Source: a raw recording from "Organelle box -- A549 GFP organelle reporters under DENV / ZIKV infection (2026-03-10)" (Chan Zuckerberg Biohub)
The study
Live A549 human lung adenocarcinoma cells, each well carrying one GFP-tagged marker (NPM1, H2BC21, ACTB, SLC3A2 or G3BP1), were imaged in 3D every 6 h on a spinning-disk confocal in two uninfected wells, a Dengue-infected well and a Zika-infected well. The collection allows organelle markers and cell state to be compared between conditions. With this marker there are 29 uninfected fields (wells A5, B5), 16 Dengue (C5) and 16 Zika (D5).

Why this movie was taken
It is one uninfected control field, well A5, not chosen for what it shows. Left panel: GFP-tagged G3BP1, a marker for stress granules, as the archive's maximum projection, which may not span the full cell depth; gamma 0.7, fixed contrast, brightest parts may saturate. Right panel: label-free phase of the same field, one plane, reconstructed from brightfield. No other channel is shown. Scale 0.353 µm per pixel. Only 4 frames, at 0, 6, 12 and 18 h after the first; cells can move, divide or detach unseen between frames. No correction for bleaching, drift or focus was added. Fields of one well may overlap and are not independent replicates.

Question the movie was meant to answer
Without virus, how is G3BP1 distributed in the cells, and do its distribution, cell shape or cell number change over 18 h?

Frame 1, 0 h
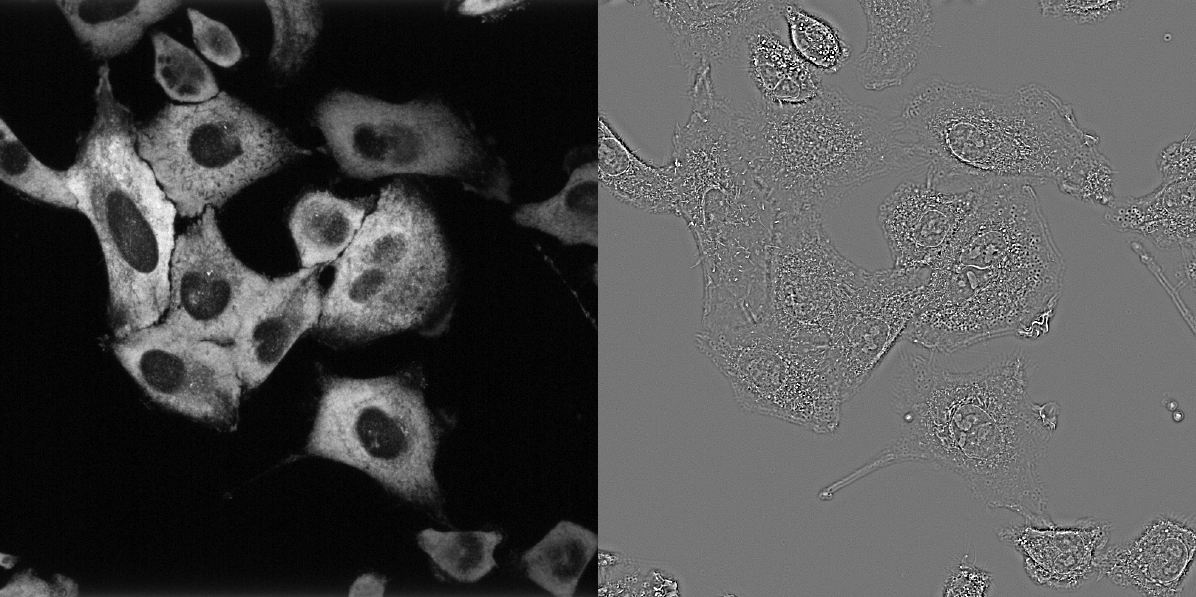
These A549 lung carcinoma cells show no stress granule response. G3BP1 is an RNA-binding protein that normally stays dispersed in the cytosol. From other work, when translation initiation is blocked, for instance through eIF2α phosphorylation, untranslated mRNA accumulates and G3BP1 crosslinks it into stress granules [PMC10830107]. Dispersal alone does not prove that translation is running: in Dengue- and Zika-infected cells initiation is repressed while granule assembly is suppressed [PMC5225315]. This uninfected field sets the baseline for that comparison.

Here GFP-G3BP1 fills the cytoplasm and is largely kept out of the nuclei, with no cell full of scattered granules. Fine dark specks and short streaks in the cytoplasm are probably organelles, such as mitochondria and vesicles, that exclude the protein. A few cells hold one or a few bright puncta, about 1 µm across or smaller, some in the hollow of a kidney-shaped nucleus, where the centrosome and Golgi usually sit. They are too few per cell to suggest a stress response, and their identity is unknown. Brightness differs between neighbours, reflecting expression level or cell thickness.

The cells are spread and subconfluent, with a cluster meeting along narrow, jagged borders and open substrate around it. One large cell has two nuclear profiles with cytoplasm between them, so it is probably binucleate, and the cell below the cluster has a long thin process, suggesting migration.

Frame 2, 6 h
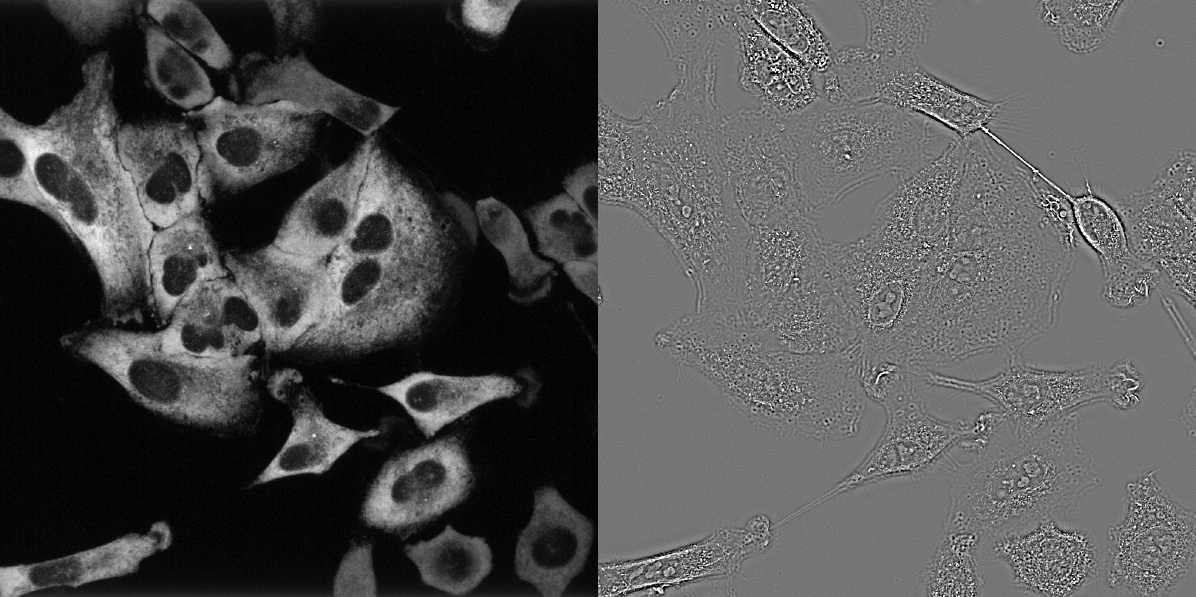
G3BP1 stays in its dispersed state while the cells move, reorganise and probably divide. GFP-G3BP1 still fills the cytoplasm, avoids the nuclei and forms no scattered granules, so six more hours of culture and imaging have not visibly triggered stress granule assembly. A few cells again carry one or two tiny puncta, several beside indented nuclei in a dimmer patch of cytoplasm. That recurrence favours a centrosome- or Golgi-associated structure over stress granules, though their identity remains unproven.

The large cell clearly has two separate nuclei and has spread more widely. Another cluster cell also appears binucleate, and one has a small micronucleus-like body beside its nucleus; such irregularities are common in carcinoma lines.

The best sign of division is a pair of dim, narrow cells joined by a straight thread about 40 µm long with a small swelling along it. They flank the place where one equally dim, spread cell lay at 0 h, as expected of daughters pulling apart on a stretched cytokinetic bridge, the swelling perhaps being the midbody. A retraction fibre between unrelated cells is still possible. More cells also occupy the cluster and the space below it, through division, migration or both. Slender cells with ruffled ends suggest active migration.

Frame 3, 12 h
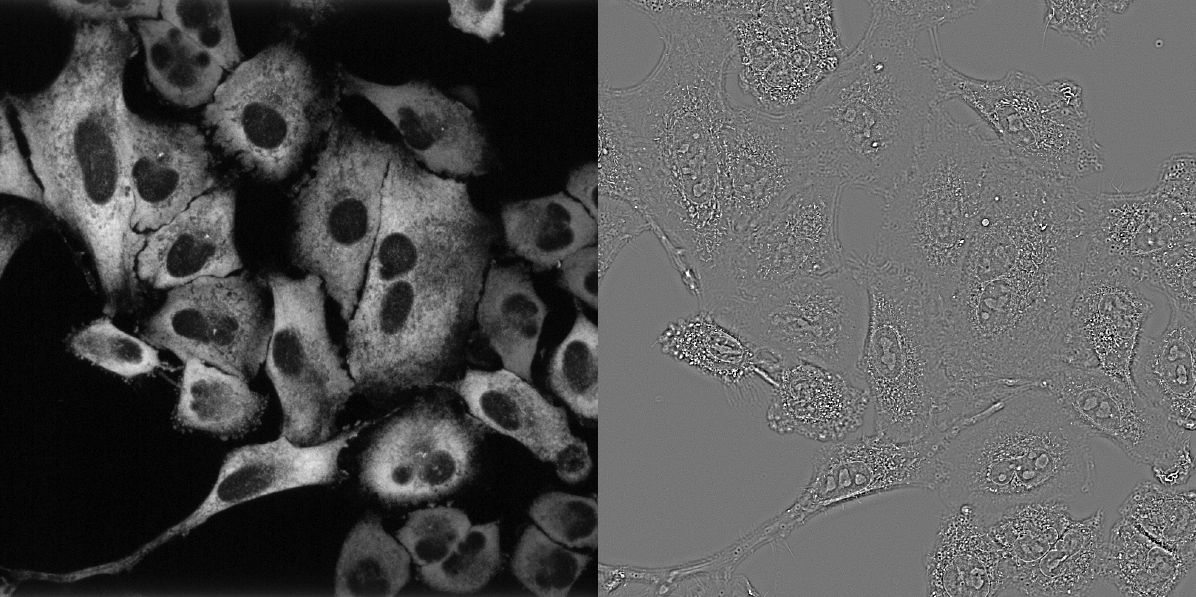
G3BP1 remains dispersed and the cell population is still growing, so 12 h of culture has not visibly triggered stress granules. GFP-G3BP1 fills the cytoplasm and avoids the nuclei. Several cells again carry one compact punctum or short streak, about 1 µm across, in the hollow of the nucleus or between two nuclear profiles. This single juxtanuclear spot is what a centrosome- or Golgi-linked structure would give, whereas stress granules would scatter through the cytoplasm; its identity is unproven.

Division probably adds cells. Two small, blebbing cells joined by a thin strand now lie where one large cell edged the cluster, as expected of daughters still sharing a cytokinetic bridge. Close pairs of small cells at the lower right, where single cells sat, fit the same reading, but no mitosis was caught and migration could contribute.

The large binucleate cell keeps both nuclei and stays spread. An upper compact cell, whose nucleus already looked irregular, shows about four separate rounded nuclear profiles, probably a lobed or fragmented nucleus, perhaps from faulty mitosis.

The 40 µm thread linking two narrow cells is gone. Two dim cells now lie spread near its former ends, neither rounded nor dying, as expected if it was a bridge that has been cut. An elongated cell stretches a very long process over open substrate, at least 80 µm to the edge of the field; one frame cannot tell a leading extension from a slowly retracting tail.

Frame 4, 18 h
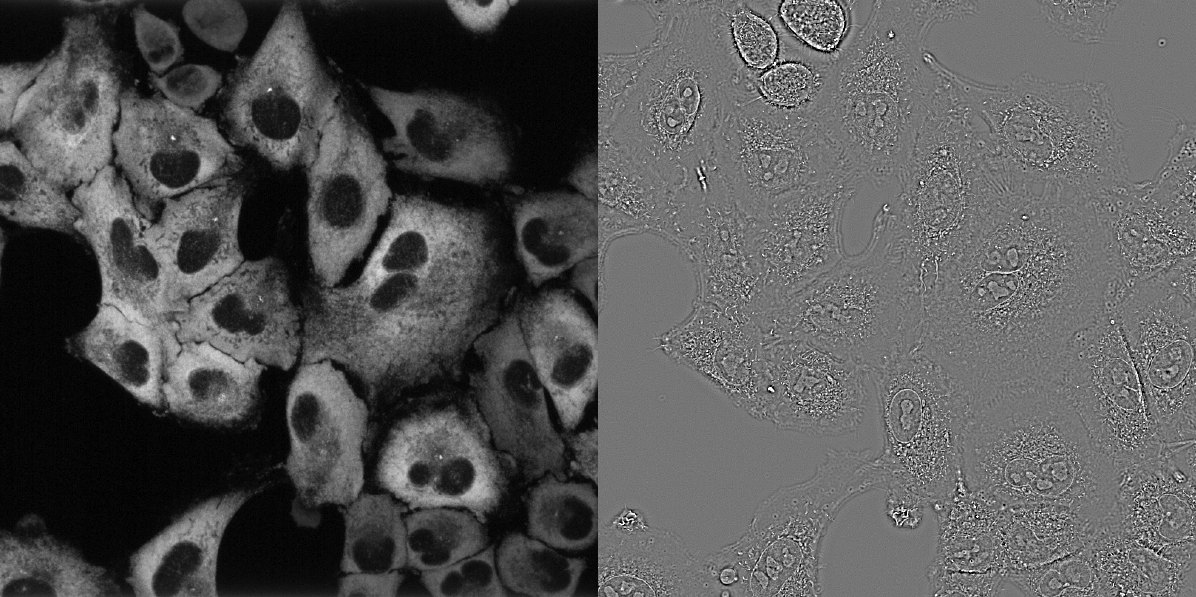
G3BP1 ends the 18 h as it began: dispersed in the cytoplasm, excluded from most nuclei and without stress granules, so this uninfected field gives a stable baseline. At least six cells carry a single bright punctum beside the nucleus, again favouring a centrosome- or Golgi-associated structure.

The two small cells joined by a strand have lost it and now spread flat against the cluster, as expected of daughters after abscission. Where one large cell lay at the upper left, two now sit, perhaps after an unseen division.

The compact cell with several nuclear profiles and its neighbour are replaced by three compact, dim cells. Two are small, touch each other and each hold a nuclear region, which fits an ordinary division into two daughters. The third, cut by the field edge, has rounded up with fine fibres at its rim, and G3BP1 fills it almost evenly around a faint irregular bar instead of a clear nucleus. That is how a cell in mitosis would look once its nuclear envelope has broken down around condensed chromosomes, though a thick rounded or loosening cell whose nucleus is only partly in the projection could look similar.

The binucleate cell spreads around the lower tip of its neighbour, which narrows and shifts. The elongated cell, probably the same one because its nucleus again holds three large nucleoli, has moved its body about 40 µm in the direction of its long process, so that process was probably leading or pulling. Short fibres remain on its other side.

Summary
G3BP1 is an RNA-binding protein that is dispersed in unstressed cells. From other work, stalled initiation frees mRNA, which G3BP1 condenses into stress granules, although translation can also be repressed without granules, as in Dengue and Zika infection [PMC5225315]. Here GFP-G3BP1 fills the cytoplasm and is mostly kept out of nuclei at 0, 6, 12 and 18 h. No cell shows scattered granules, only sparse tiny puncta, usually one beside a nucleus.

Around this stable protein pattern, the cells reorganise. At 0 h they form a loose cluster with open substrate around it. By 6 h slender cells with ruffled ends have appeared, and a thread about 40 µm long links two dim, narrow cells where one dim cell had lain. By 12 h that thread is gone, an elongated cell has a very long process, and two small cells joined by a strand edge the cluster. By 18 h that pair has separated and spread, as expected of daughters after abscission, neighbours crowd the lower right, and one rounded cell at the upper edge may be in mitosis. The large binucleate cell keeps two nuclei throughout. Growth is probably mostly division.

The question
The movie answers it partly. G3BP1 distribution is clear at the four sampled times: dispersed in the cytoplasm, largely excluded from nuclei, without visible stress granules. The same imaging does show scattered granules in infected fields of the dataset, so their absence here is meaningful. Granules that formed and dissolved between frames, or lay outside the projection, would be missed, and the marker does not report translation itself.

Cell shape changes clearly, with cells elongating, spreading and flattening; compare 0 with 6 h and 12 with 18 h. Cell number in the field rises, from just over 20 to just over 30 including cut-off edge cells, and cells come to cover over half of the field instead of about a third, but division and migration cannot be separated. The joined pairs at 6 and 12 h, each separated one frame later, best support division. One field cannot represent all uninfected cells or show how infection differs.

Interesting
1. Tiny G3BP1 puncta recur beside indented nuclei at all four times, typically one per cell and about 1 µm across. They could mark a centrosome- or Golgi-associated pool, small RNA granules or tag aggregates. The recurrence is sure; the identity is not. Co-staining for pericentrin, GM130, a P-body marker and poly(A) RNA, plus cycloheximide, which dissolves stress granules, would separate these.

2. The large binucleate cell stays in interphase-like form and spreads, and a lower cell also shows multiple nuclear profiles from 6 h. Failed cytokinesis or fusion could explain this, perhaps with slowed cycling. Two nuclei are sure; their origin is unknown. A nuclear label with a FUCCI reporter, imaged every 10 minutes, would show it.

3. Two compact upper cells, one with about four nuclear profiles (12 h), give way to three (18 h): a touching pair with nuclei and a rounded cell without a clear nucleus. One ordinary division plus a neighbour entering mitosis explains this most simply; multipolar division or detachment is less likely but not excluded. Confidence is moderate, because the event fell between frames. Imaging histone and tubulin every few minutes would test it, with annexin V to check for dying cells.

